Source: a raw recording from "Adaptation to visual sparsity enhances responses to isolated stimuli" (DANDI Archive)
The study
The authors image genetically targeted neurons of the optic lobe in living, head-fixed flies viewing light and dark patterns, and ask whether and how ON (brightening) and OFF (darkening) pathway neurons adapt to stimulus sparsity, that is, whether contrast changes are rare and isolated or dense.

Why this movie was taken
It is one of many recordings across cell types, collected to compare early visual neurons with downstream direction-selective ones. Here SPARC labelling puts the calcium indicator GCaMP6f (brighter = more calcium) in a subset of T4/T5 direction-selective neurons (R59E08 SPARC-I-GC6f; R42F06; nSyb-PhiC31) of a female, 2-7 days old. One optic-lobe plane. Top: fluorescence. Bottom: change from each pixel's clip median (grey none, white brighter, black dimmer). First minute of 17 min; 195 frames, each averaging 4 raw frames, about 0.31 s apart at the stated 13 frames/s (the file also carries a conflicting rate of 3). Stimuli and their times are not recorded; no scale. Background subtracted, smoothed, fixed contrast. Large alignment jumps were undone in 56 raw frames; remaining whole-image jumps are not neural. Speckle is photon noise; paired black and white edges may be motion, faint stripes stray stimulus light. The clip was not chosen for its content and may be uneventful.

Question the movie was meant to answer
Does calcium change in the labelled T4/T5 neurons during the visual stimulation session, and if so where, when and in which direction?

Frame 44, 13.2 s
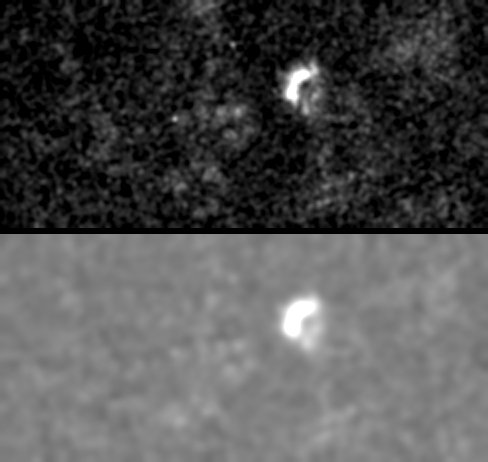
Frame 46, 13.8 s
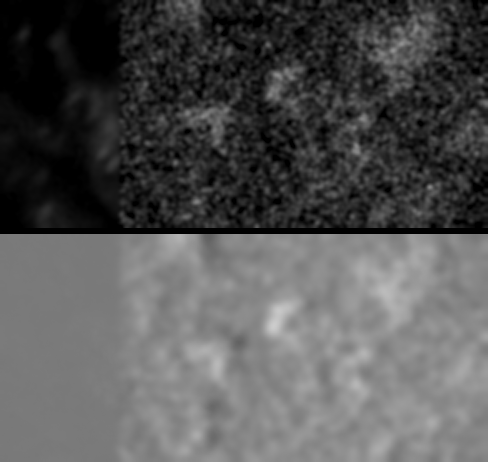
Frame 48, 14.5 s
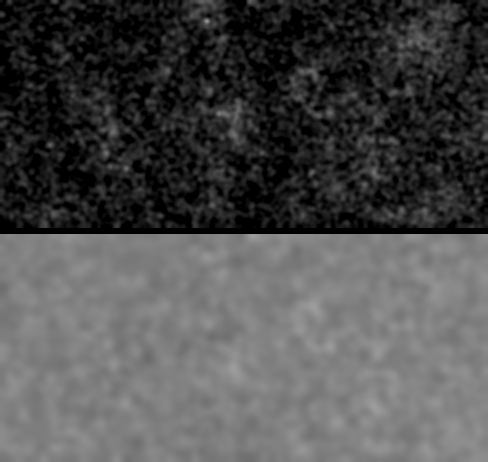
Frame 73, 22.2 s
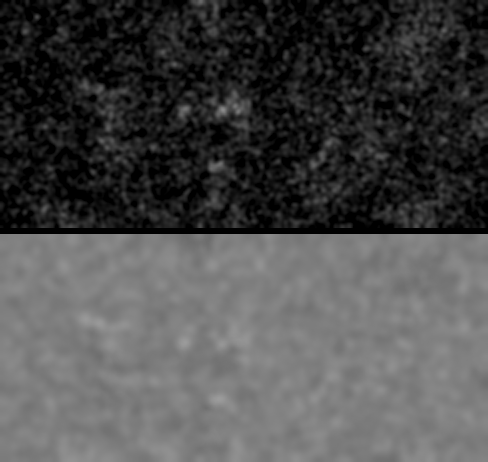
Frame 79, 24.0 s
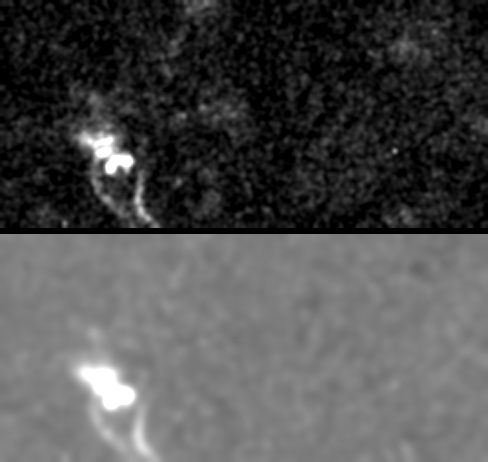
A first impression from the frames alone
Four successive sweeps look like ON and OFF edges run one way, then ON and OFF edges run the other way. Seen: at 11.1-13.2 s activity runs from the arch side toward the curved arbor while noise rises. At 23.7-25.8 s it runs the same way while noise falls. At 33.2-35.4 s it runs back while noise rises. At 45.5-47.4 s it goes from the corner arbor to the cluster to the beaded neurite, broadly back again, around a fall in noise. The notes rejected a single direction for the last burst because of weak swellings at 45.2 s, but its strong events are ordered. Established: T4/T5 are retinotopic. Inference: edge direction may be recoverable from the neurites without the stimulus log, as an alternation of polarity within each direction. With one pass per condition this is a hypothesis.

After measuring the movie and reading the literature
Light and dark edges cross fly motion map
In two of two flies filmed from the start of this session, motion-sensing neurons lit up in order across the image, twice left to right and then twice right to left on the same clock, as expected if edges crossed the fly's view one way and then the other, although one of the eight sweeps is ordered only when an early group of responses is set aside.

What could not be tested comes first. The file has no stimulus log and only its first minute was supplied, so neither the stimulus nor later cycles could be compared. And sweep 1 of this movie, taken whole, has no order (rho 0.16).

T4 and T5 neurons report local motion of light (T4) and dark (T5) edges, and neighbouring cells look at neighbouring points (established). An edge should light their arbors in turn, and one moving the other way should reverse the order.

Background photon noise, a proxy for stray stimulus light, rises, falls, rises, falls and rises again. Each ramp carries a burst of activity. Sweep 2 runs left to right (rho 0.97); sweeps 3 and 4 run right to left (-0.72, -0.80). Sweep 1 runs left to right only after an early group at the corner, streak and top edge is set aside (0.96), a cut made after seeing the data. The arc lights 18 frames into sweep 1 but 3 into sweep 3, the arch 14 and 9; streak and top do not swap.

The stronger evidence is rec_16123816, another T4/T5 fly filmed from the start of a session of equal length. With onsets fixed beforehand, 4 of 4 sweeps have the predicted sign (+0.77, +0.59, -0.59, -0.51), and its band latencies mirror between sweeps 1 and 3. Over both flies, 7 of 8 sweeps are ordered as predicted; with widely spaced events only 4 of 8 are significant, 3 have the right sign and 1 is null. Site by site, latencies repeat within 2 frames in 38 of 50 same-direction pairs and 15 of 101 opposite pairs, but a mirror correlation at single sites is significant in only 1 of 8 pairings. The reversal is thus clear regionally, not cell by cell. Averaging and filled borders cannot explain it, though sweep 2 here falls largely in jump frames; the second fly's caption lists no such jumps.

Order and reversal are seen. That edges caused them is inferred (about 0.9 for opposite directions). That each pair was light then dark rests on noise in one fly (about 0.8). Real-world direction and T4 or T5 identity are unknown.

This is ordinary biology: ON and OFF edges in four directions are routinely shown to identify T4 and T5 terminals (PMC8769539), and one laboratory always starts T4/T5 recordings so (PMC13211874). The source article could not be opened. What is left is practical: a missing stimulus schedule can partly be rebuilt from the images.

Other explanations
1. Whole-field brightening and dimming, order set by cell delays (0.04). For: noise ramps; corner and streak light early in all three rises. Against: fixed delays keep order, but regional order reverses in two flies.
2. One direction only, sweeps 3 and 4 simply faster in latency (0.03). For: most sites are about 10 frames earlier in sweeps 3 and 4, which alone would give sums near 23 (50 of 101 opposite pairs lie at 20-25), and the single-site mirror test is weak. Against: the sign of latency vs x changes; band sums vary less than differences.
3. Chance among few events (0.01). Against: 4 of 4 predicted signs in a second fly on fixed windows; the same windows give -0.79, 0.13, -0.20, -0.28 in mid-session T4/T5 and -0.65, -0.11, 0.58, -0.51 in Tm3.
4. Motion, alignment jumps, averaging or excerpting (0.01). Sweep 2 of main peaks mostly in jump or filled frames (82-88) and cannot be retested without them; sweeps 3 and 4 have none among their spaced events (same n). The second fly's caption lists no undone jumps. Averaging 4 raw frames blurs time by 0.31 s and cannot create opposite orders; choosing the first minute explains why an opening block is seen.
5. Tissue-borne spread (0.01). Against: same clock in two flies.
6. Compatible addition: a second, displaced or non-directional group causes sweep 1's early events (0.6). Early sweep-1 and late sweep-4 events (+17 to +19) occur in both flies.

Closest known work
Nearest: PMC8769539 (passages opened). Same: GCaMP6f in T4/T5, ON and OFF edges (20 deg/s) in four or eight directions, four directions used to identify terminals, T4/T5 stated to be retinotopic. Differs: known pseudo-random stimulus; no recovery of a missing schedule.
PMC13211874 (passages opened): T4/T5 recordings 'always started' with ON and OFF edges in four directions for ROI selection. Same: opening edge block. Differs: another laboratory and question.
PMC5047565 (passages opened): topographic maps of T4/T5 terminals with R42F06. Differs: gratings, no latency order.
PMC8371135 (passages opened): receptive fields of T5 inputs with bars; no sweep in the passages read.
Left as new: only that the schedule of this archive can be partly read from its images.

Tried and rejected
Noise-ramp shape as a test of direction: inconclusive. Polarity by noise in rec_16123816: not possible. Onsets by eye (73, 152) replaced by the 40-frame grid. Single-site mirror correlation: significant in only 1 of 8 opposite pairings. Whole-window order in main sweep 1: rejected. Sliding windows: the mid-session T4/T5 and Tm3 movies never gave the ++-- pattern (best minimum signed rho -0.14 and -0.22); rec_16123816 reached 0.83 at the predicted onset, main only 0.31 because of sweep 1. Mi1: none. Threshold and binning: signs hold in all 8 settings in both flies, though main sweep 1 falls to 0.40 in some and one second-fly value to -0.43. The fifth ramp (186) lights corner, cluster and streak close together, perhaps a perpendicular direction; the clip ends after 10 frames.

